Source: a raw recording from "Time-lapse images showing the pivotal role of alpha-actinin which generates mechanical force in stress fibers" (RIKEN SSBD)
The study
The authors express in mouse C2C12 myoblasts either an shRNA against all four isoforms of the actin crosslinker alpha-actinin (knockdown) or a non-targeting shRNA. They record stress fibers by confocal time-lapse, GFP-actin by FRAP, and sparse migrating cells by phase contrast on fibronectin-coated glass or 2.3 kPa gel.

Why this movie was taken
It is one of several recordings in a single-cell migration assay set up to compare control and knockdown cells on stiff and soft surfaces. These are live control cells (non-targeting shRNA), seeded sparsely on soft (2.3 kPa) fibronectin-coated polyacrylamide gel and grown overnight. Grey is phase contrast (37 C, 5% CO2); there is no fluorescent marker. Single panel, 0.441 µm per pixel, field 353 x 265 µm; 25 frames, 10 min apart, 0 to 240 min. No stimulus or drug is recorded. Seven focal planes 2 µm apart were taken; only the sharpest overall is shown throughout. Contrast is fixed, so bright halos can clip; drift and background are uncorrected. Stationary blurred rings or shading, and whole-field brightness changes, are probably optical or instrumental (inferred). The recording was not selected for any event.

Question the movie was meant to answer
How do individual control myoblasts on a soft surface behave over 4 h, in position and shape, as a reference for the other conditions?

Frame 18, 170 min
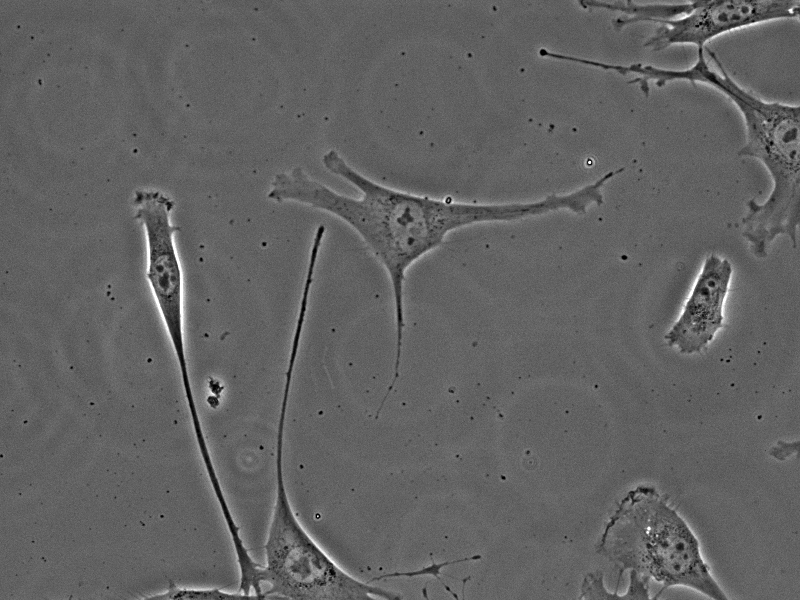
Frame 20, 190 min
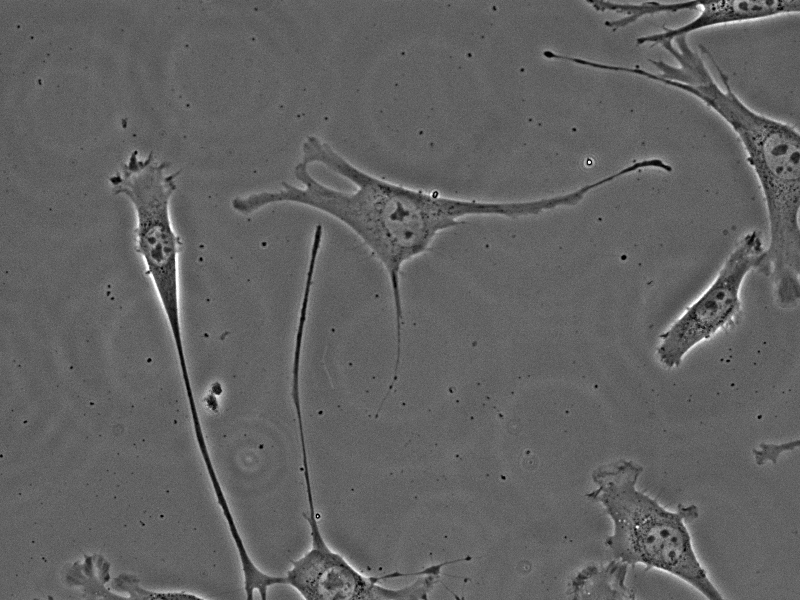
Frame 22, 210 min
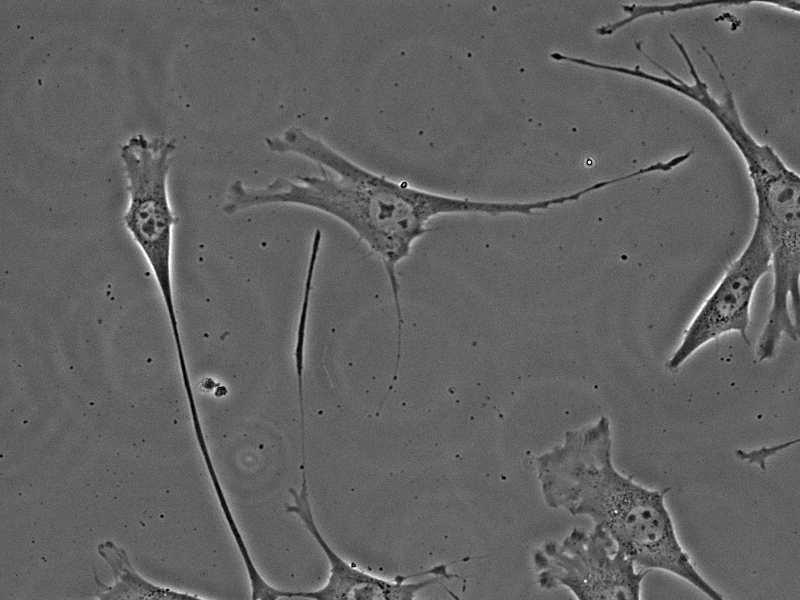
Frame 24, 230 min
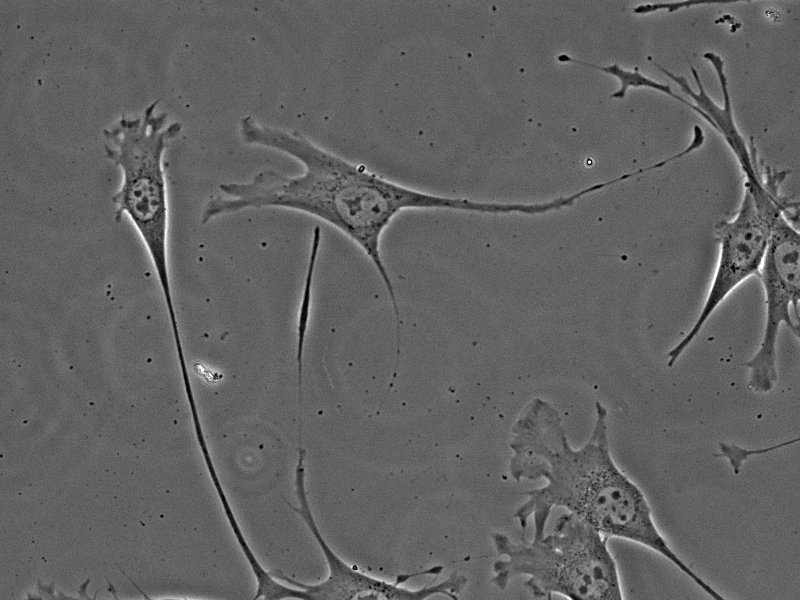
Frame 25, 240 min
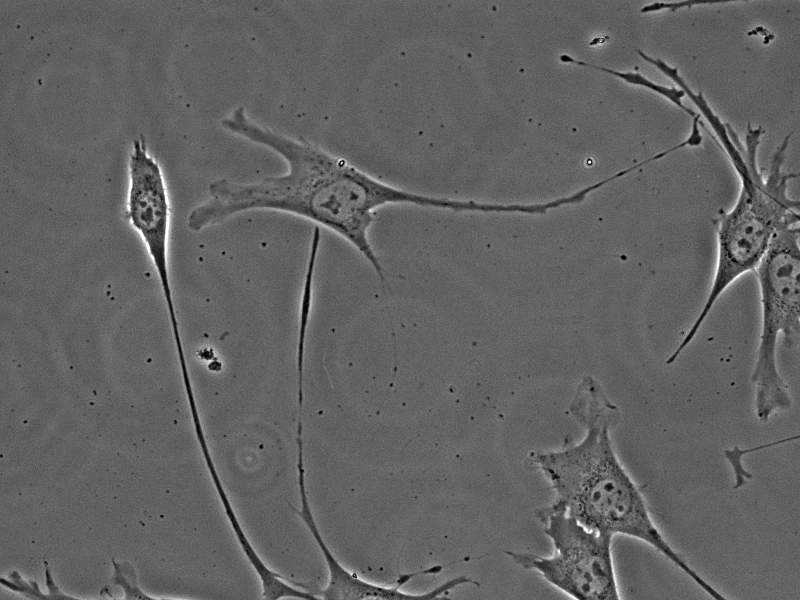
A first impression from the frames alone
A nearly pinched-off tail segment contracts toward its own tip, away from the cell body, and is then reconnected by cytoplasm from the base. From 190 to 220 min the boundary between thick distal tail and thin thread moves by my estimate about 20 µm toward the anchored tip, and the segment condenses into a dark spindle. A simple rear-retraction model would move tail cytoplasm toward the body. At 230-240 min material from the base thickens the thread again and the bulge slims, so a tail close to severing is refilled. The segment may behave like a semi-autonomous contractile fragment anchored at its tip. Passive tension-driven pearling or capillary-like thinning could also explain it. The notes record the thinning and refilling but not the reversed direction of retraction.

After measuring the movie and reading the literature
A nearly severed cell tail shrinks, then refills
In one crawling muscle-precursor cell, the tail thinned to a barely visible thread, the far piece bunched up toward its own fixed tip, and within 20 minutes cell material began to spread back along the thread from both sides.

What cannot be settled first: there is no myosin, actin or membrane marker, no laser cut, no inhibitor, and one image per 10 min. Whether the tail piece contracts actively is therefore untested. What follows is one measured event.

A bipolar control myoblast on soft gel moves away from a tail tip that stays within 2.6 um. From 90 to 190 min the proximal half of the tail thins while the distal half keeps its thickness. Between 200 and 220 min the thread fades to a few grey levels, and the boundary of the thick distal tail moves about 22 um toward the tip (14 um if counted from the gradual edge at 190 min; between 190 and 200 it first moved the other way). The segment shortens from about 75 to 54 um and forms a dark spindle, with its integrated darkness falling by up to 11%.

The first reader's observation stands, with refinements. Complete severing is not shown: a faint thread probably persists, though its signal is weak. Refilling is partial and two-sided: a forked base protrusion follows the thread while the distal piece spreads back about 9 um. The bulge never turns back and slims only about 9%.

Could the recording have made this? Drift cannot. The movie shows one fixed plane of seven, so part of the darkening may be the tail rounding upward, but a single plane does not make a boundary move or a thread fade and return beside sharp, still particles. Sampling at 10 min could hide a brief complete break.

Two nodules converge between 200 and 210 min, as shortening predicts, but elastic recoil would do the same. Recoil or pearling and active contraction are about equally likely.

Pinching with later re-engagement was seen by eye in 2 of 5 other movies opened, both controls. In 0207_7 one of three nearly cut pieces is clearly re-engaged, and one moves about 7 um tipward; its 50 min frame coincides with a plane change, the 60 and 70 min frames do not. In 0207_11 a compact piece is reached again at 70 min but does not move tipward. Neither of two knockdown movies shows re-engagement; 0204_10 was only sampled; a neighbouring fibre here did not form a spindle. Numbers are too small to compare conditions.

The nearest paper opened reports cells rupturing into motile pieces after microtubule loss. What may be new is only the partial refilling. The likely source, Katsuta et al. 2023, could not be opened. Once the neck is weaker than the tip adhesion, shrinking toward the tip is what simple mechanics expects, so I score this modestly.

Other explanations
1. Passive recoil, or surface-tension/pearling redistribution, with no local active contraction. For: bulge beside a thin thread, roughly kept signal, beads on threads in sister movies. Against: one long spindle rather than a bead series, slow motion. Not excluded; about 40% as main driver, equal to active contraction.
2. Focus, halo or plane-selection artefact. For: phase darkness is nonlinear, and one plane of seven is shown, so a tail lifting or rounding up could look darker. Against: constant plane, sharp fixed particles, moving boundary, thread lost and regained in consecutive frames. Under 5% for the whole event; the apparent thickening alone could be partly height.
3. Stage drift or tip slip. Excluded as the cause.
4. A packet of material travelling along the tail. For: the bulge keeps moving tipward after the boundary turns back. Against: the proximal end itself moved; no packet was seen entering from the body. About 15%.
5. Refilling is an independent new protrusion overlapping the old thread. For: it forks off-axis at 200-220 min. Against: the surviving branch follows the thread, and the distal piece extends toward it. About 20% (a rival for the refilling only).

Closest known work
Nearest opened: PMC7265309 (passages): dendritic cells with microtubules depolymerised or Lfc lost rupture into motile pieces or cytoplasts. Same: loss of coherence gives separately active pieces. Differs: drug- or mutation-dependent, confined amoeboid cells, no refilling in the passages read. Left as possibly new: partial refilling of a pinched tail in untreated-type myoblasts.
PMC11347286 (opened, passages): same cells and gel; cut stress fibres retract viscoelastically. Differs: fibres inside cells, not a whole tail segment.
PMC10723291 (abstract only): C. elegans distal tip cell fragments when Rac is lost. Differs: in vivo mutant.
PMC9856751 (abstract only): Drosophila neurites severed by mechanical tearing. Differs: developmental pruning.
PMC11473597 (abstract only): migrasomes on retraction fibres. Differs: vesicles, not a spindle of tail cytoplasm.

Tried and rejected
A first automatic tip finder jumped to a neighbouring cell or halo and was replaced by one confined to the tail axis. The centreline trace strays onto a particle near y 412 at 230 min, so thread contrast was remeasured on a fitted curve. Maximum-depth values in the faint thread equal the empty-background maximum (11 vs 11-12), so that measure does NOT show continuity; only the 20-row average does, weakly. A neighbouring retraction fibre thinned with beads but no spindle or refilling. Fragment sizes in sister movies include attached parts when they touch the crop edge, so they are rough. Searches for tail tearing, fragment re-fusion and return along retraction fibres gave no direct match.

